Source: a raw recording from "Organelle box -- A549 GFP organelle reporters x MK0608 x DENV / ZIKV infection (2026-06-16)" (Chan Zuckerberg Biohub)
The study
Live A549 human lung adenocarcinoma cells, each well carrying one GFP organelle marker and one mCherry virus reporter, are imaged with or without dengue or Zika virus, and with MK-0608 (an inhibitor of viral genome replication) or its solvent DMSO.

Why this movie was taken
It is one of 8 fields of the uninfected well given 30 µM MK-0608, a drug-only control for the Zika wells; nobody chose it for what it shows. Top left: GFP-TOMM20, mitochondrial outer membrane. Top right: label-free phase, one plane. Bottom left: mCherry pAL17, a Zika translocation sensor; from general knowledge, such sensors are anchored in the endoplasmic reticulum and move into the nucleus once cut by the viral protease. Bottom right: merge, GFP green, mCherry magenta. Spinning-disk confocal, 0.353 µm per pixel. Only 4 frames, at 0, 6, 12 and 18 h after the first frame; the time of drug addition is not stated. GFP is a maximum projection that may not span the whole cell depth. Contrast is fixed, gamma 0.7, and the brightest parts can saturate. Bleaching, drift and focus are uncorrected, and cells can move, divide or detach unseen between frames.

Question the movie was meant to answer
Without virus but with the drug, what do the mitochondria, the sensor's distribution and the cell layer look like over 18 h, and does anything change?

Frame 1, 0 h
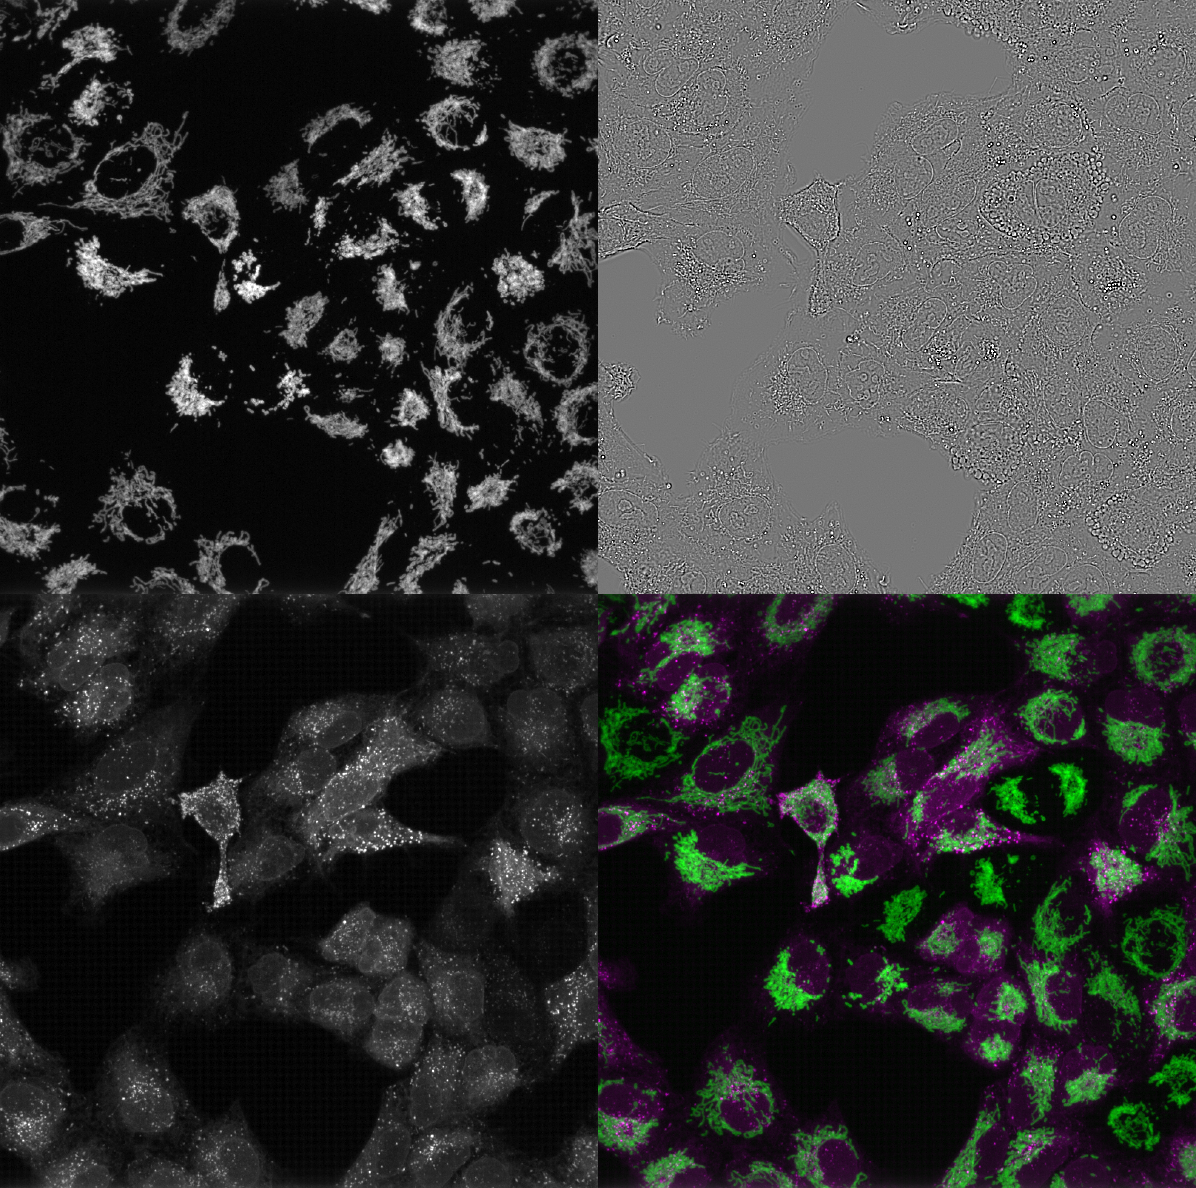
These are A549 lung carcinoma cells, an epithelial line that spreads as a flat layer and keeps dividing until it is crowded. Their mitochondria continually fuse, divide and travel along microtubules, and GFP-TOMM20 shows the shape of this network but not its respiration. MK-0608 is a nucleoside analogue that stops the flavivirus polymerase copying RNA [PMC4862633]. Some related 2'-C-methyl ribonucleosides also inhibit the mitochondrial RNA polymerase [PMC3499576], so this virus-free well tests whether the drug alone disturbs mitochondria, sensor or growth. With no viral protease present, the sensor should stay uncut.

The layer is spread but not confluent: three main bare gaps, about 17% of the field, remain for cells to fill. Most cells hold a dense tubular network around or beside the nucleus, with long filaments in the broadest ones. One cell beside a narrow, tailed neighbour has swollen, rounded mitochondria, and two cells between the left and lower gaps hold short, beaded ones. This patch is therefore partly fragmented from the first frame, perhaps from stress; cells like these also occur in an uninfected solvent-only field, so the drug need not be the cause.

The sensor varies widely between cells. It appears as fine cytoplasmic haze and thin nuclear rims, as expected of an endoplasmic reticulum anchor, plus puncta, possibly lysosomes or aggregates. One large cell ringed with round vesicles, probably lipid droplets or vacuoles, has almost none. Most nuclei carry diffuse signal slightly below or near that of their cytoplasm, so some nuclear signal does not mean infection; in an infected solvent-only field, clearly positive nuclei outshine their cytoplasm severalfold. Drug exposure before this frame is unknown, so this is not necessarily an untreated baseline.

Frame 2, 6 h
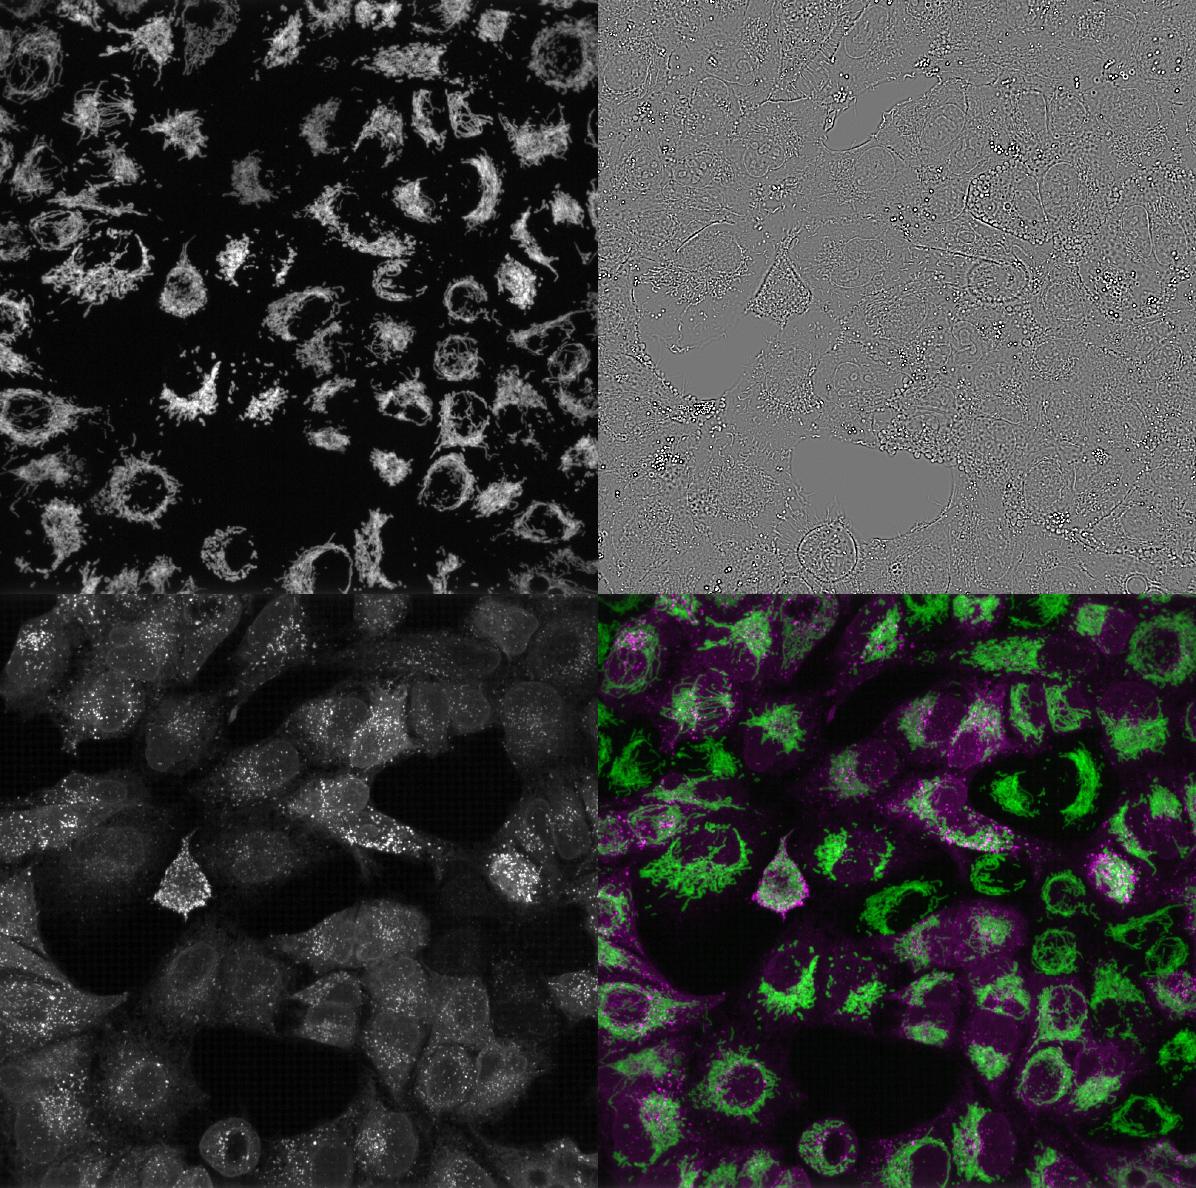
The A549 layer is closing its gaps, and cells clearly tolerate the drug well enough to move and spread. Bare ground has fallen from about 17% to 4% of the field: the upper gap is a slit, and the left and lower gaps, already divided by a thin bridge of cells at 0 h, have shrunk and moved further apart as cells pushed in. Migration and spreading could do this alone; six-hour sampling cannot count divisions. The narrow, tailed cell has moved its body about 30 µm toward where its tail had pointed and now trails a thin process behind, a sign of active crawling.

Mitochondria stay mostly tubular, often wrapping the nucleus. The cell with swollen mitochondria, still recognisable by its position, now holds smaller ones, but they remain short and rounded, so the network has not recovered its tubes.

At the edge of the lower gap, where a flat cell with an outlined nucleus lay at 0 h, a cell has rounded up and is held by thin retraction fibres. It is almost certainly mitotic: the nuclear rim is gone, its mitochondria are short separate pieces around the centre, and both sensor and mitochondria are excluded from an oval of roughly 7 by 11 µm, the size expected of condensed chromosomes. Mitochondria normally fragment at this stage so that both daughters inherit them [PMC8595210]. A chromosome label would be needed to name the phase.

The sensor shows no general shift into nuclei, as expected without viral protease.

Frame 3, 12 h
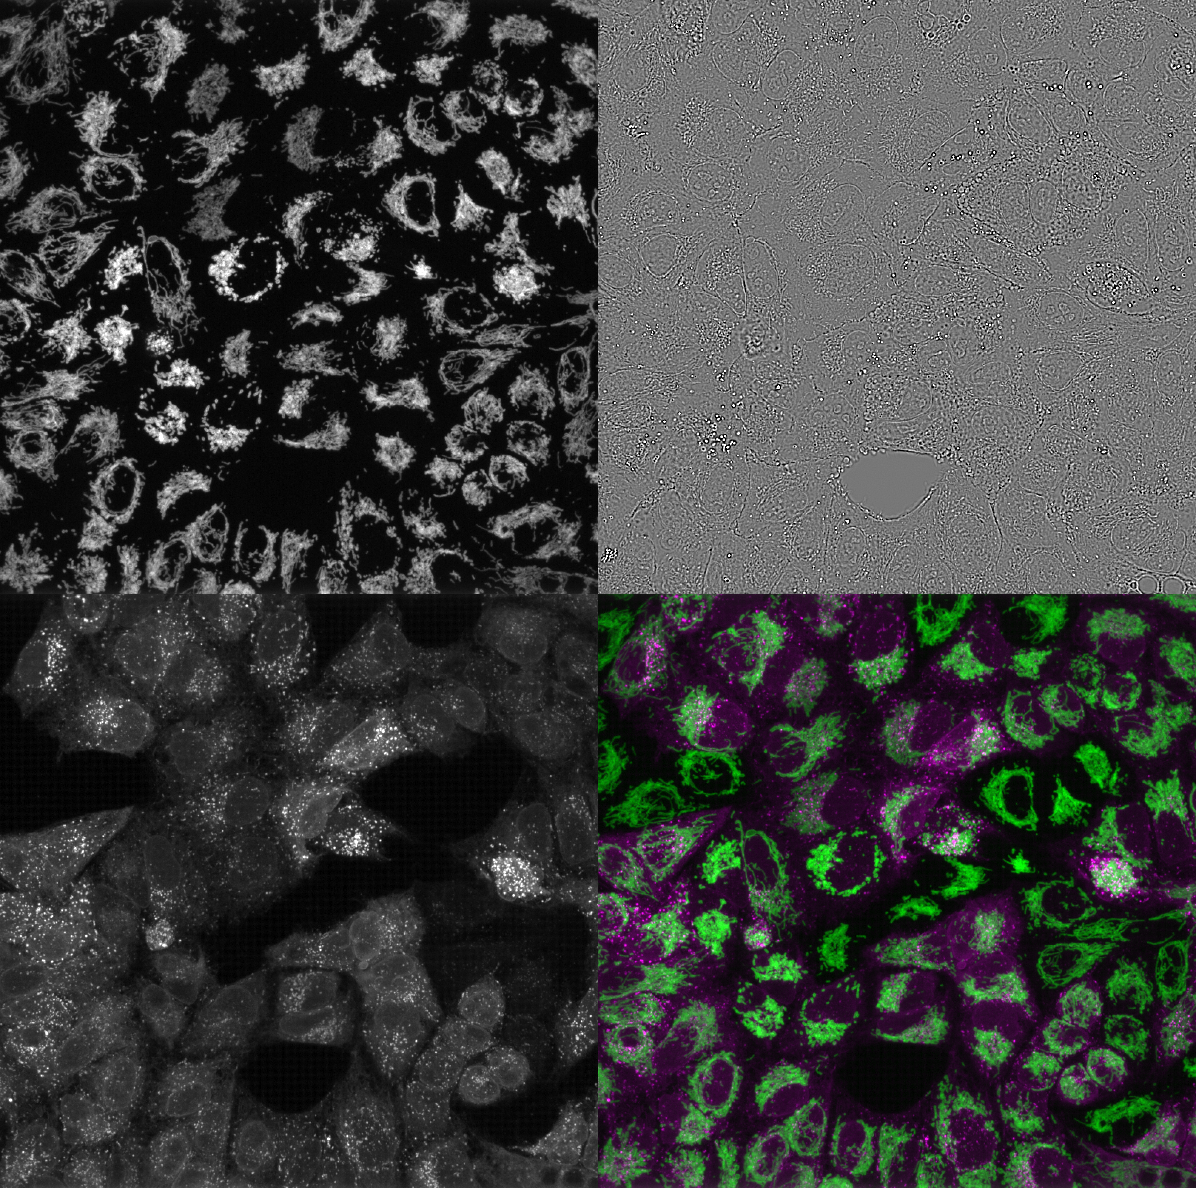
The A549 layer is nearing confluence. The left and upper gaps are now covered, and only a smaller, smooth-edged lower gap remains, about 1% of the field. Mitochondrial networks are more numerous and packed closer together, and tight groups of small cells sit right of that gap, including two small rounded cells pressed face to face. These are probably recent daughters, so proliferation likely adds to spreading. Where the rounded, probably mitotic cell stood at the gap edge there are now flat neighbouring cells with outlined nuclei and tubular networks. This fits completed mitosis, with nuclear envelopes rebuilt and mitochondria fused again, although crowding prevents a certain match of mother to daughters.

Most mitochondria remain tubular, but several cells around the closed left gap hold short or beaded ones. The cell with swollen mitochondria at 0 h, probably the same one, has a large nucleus encircled by bright, rounded mitochondria, so its fragmented state has lasted about 12 h. Local stress, a high load of the TOMM20 reporter, or a slow drug effect on susceptible cells could explain this. Where the tailed cell was heading, a small, round, sensor-rich body with fragmented mitochondria lies, possibly that cell shrunken and dying.

The sensor shows no general nuclear shift. Its dark patches are mostly low-expressing cells, since mitochondria fill them.

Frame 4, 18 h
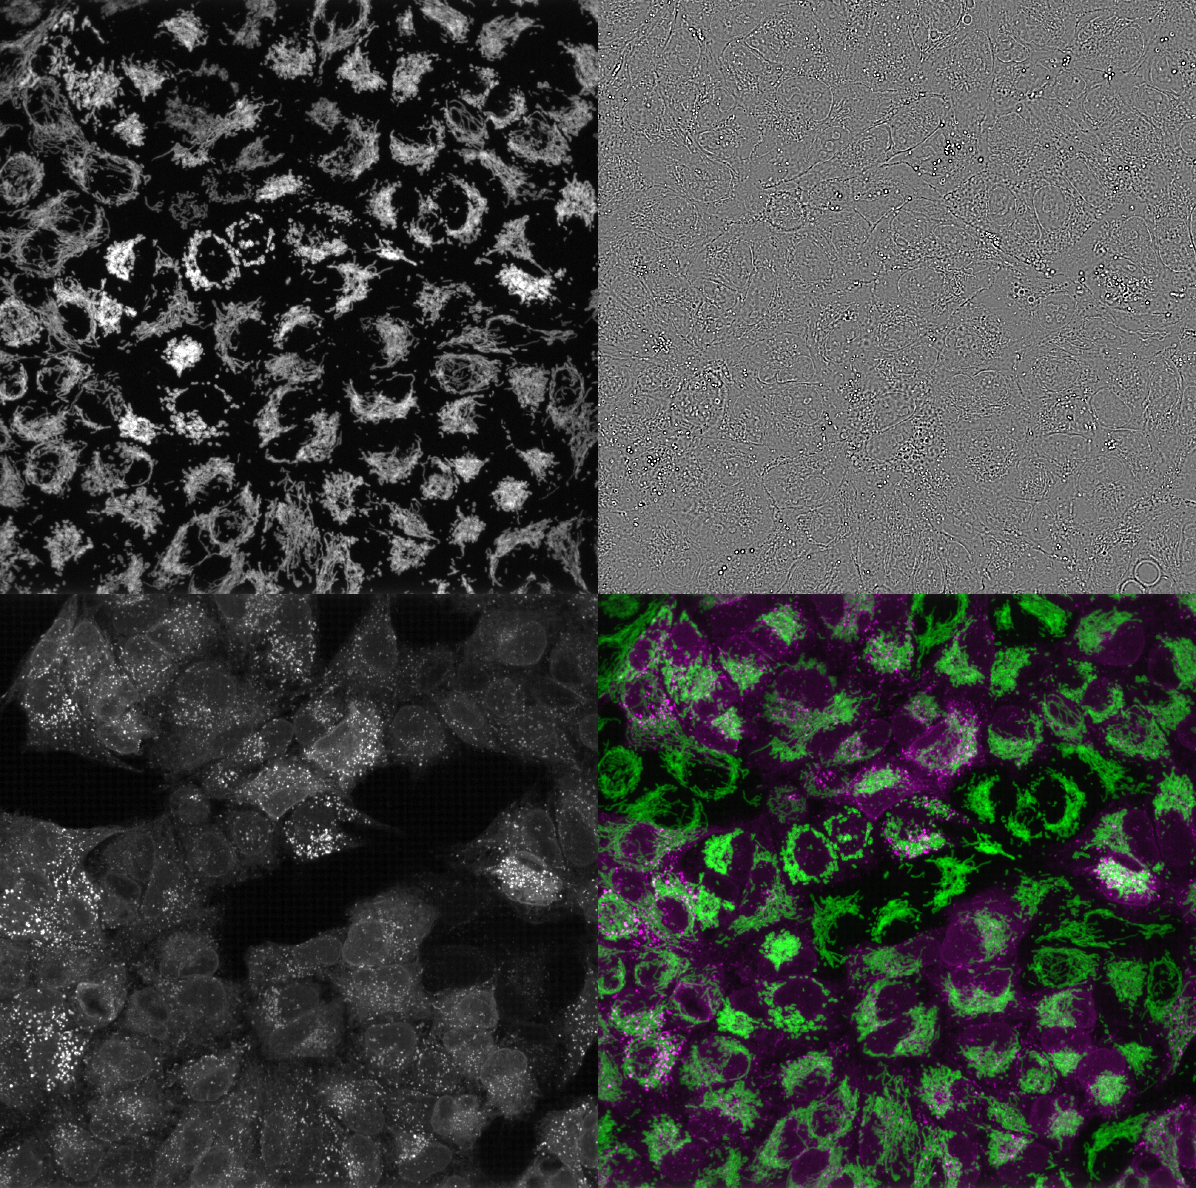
The A549 layer has finished closing. The lower gap is gone, and cells bordering it have spread over the site, those below sending long mitochondrial filaments toward it. Thus 18 h under MK-0608 has not blocked migration or spreading. Since 0 h the area filled by mitochondria has grown about 1.8-fold while cell-covered ground grew only about 1.2-fold, so cells have probably been added by division, by entry from outside the field, or both.

Where one cell had a ring of swollen, rounded mitochondria, two smaller rings now lie side by side, around nuclei roughly 14 to 16 µm across where the earlier one was about 19 µm. They are probably daughters that inherited the fragmented state, although a neighbour moving in is possible. If so, the cell was able to divide despite its unusual mitochondria. Nearby, one weakly labelled network has likewise been replaced by two, again suggesting division. A few other cells in this left-central patch keep beaded mitochondria, while most of the layer remains tubular. Such cells, including neighbouring rings, also occur in an uninfected solvent-only field, so fragmentation looks like background variation between cells rather than a drug response, though one field cannot exclude a slow effect.

The small sensor-rich body is no longer recognisable; detachment, engulfment or movement could explain that. The sensor remains hazy, rim-like and punctate with no layer-wide move into nuclei, as expected without viral protease.

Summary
A549 cells behave as a growing epithelial layer: they crawl and spread into free space, and very probably divide, while their mitochondria continually remodel. At 0 h bare gaps took up about 17% of the field, and most cells held dense tubular networks labelled by GFP-TOMM20, although a few near the left and lower gaps already had swollen or beaded mitochondria. By 6 h cells had narrowed the gaps to about 4%, and a tailed cell had moved its body, leaving a thin process behind. A flat cell beside the lower gap had rounded up on retraction fibres, lost its nuclear rim and excluded sensor from an oval centre, so it was almost certainly mitotic. By 12 h only a small lower gap remained (about 1%); flat cells had replaced the rounded one, and tight groups of small cells suggested recent divisions. By 18 h cells had covered that gap too, with more networks packed together. Most mitochondria stayed tubular, but a left-central group kept beaded or rounded ones, including two neighbouring rings where one had been. The sensor stayed as haze, nuclear rims and puncta. One small, sensor-rich cell body, possibly dying at 12 h, was no longer recognisable at 18 h.

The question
The movie answers partly. Under the drug and without virus, the layer changes by closing its gaps and becoming denser (0, 6, 12 and 18 h). Mitochondria remain mostly tubular at every time, with local fragmentation in a few cells from 0 h onward. The sensor shows no layer-wide move into nuclei: most nuclei sampled at 0 and 18 h are near or below their cytoplasm, whereas in an infected solvent-only field many become severalfold brighter than it by 12 and 18 h. Strong nuclear excess, not nuclear signal as such, is therefore the useful infection readout. No widespread cell loss is visible, although cells could detach unseen. An uninfected solvent-only field also becomes denser and contains similar beaded cells and punctate sensor, which argues against an obvious drug effect. With one field per condition compared, a 6 h solvent frame missing and drug timing unknown, subtle or slow effects, including slower growth, cannot be excluded. GFP-TOMM20 does not report mitochondrial function.

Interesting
First, a cell with rounded mitochondria, fragmented since 0 h, is replaced by two adjacent rings with smaller nuclei at 18 h. Daughters may have inherited a fragmented state. Its mitochondria are also brighter than most, so a high TOMM20 reporter load is as plausible as stress or impaired mitochondrial gene expression, and similar cells exist without the drug. Confidence is moderate for division, low for the cause; imaging every 10 minutes with a chromosome label, plus measuring reporter level, mitochondrial transcripts and membrane potential against DMSO, would test it.

Second, large sensor puncta on the left side are about twice as numerous at 18 h as at 0 h or 12 h, but individual puncta are not brighter, and large puncta also increase in the solvent-only field. Part of the change is simply cells filling ground that was bare. Since mCherry-type proteins resist lysosomal degradation [PMC10085801], they may accumulate there; aggregation or arrival of puncta-rich cells are alternatives. Confidence is moderate for the change, low for the cause; a lysosome marker and cell tracking would help.

Third, cells with almost no sensor persist through 18 h yet contain well-labelled mitochondria. They may have lost or silenced the sensor, and would be blind spots in infection scoring. Confidence is high for low signal, low for the cause; sorting, regrowth and measuring sensor DNA and RNA would distinguish these.

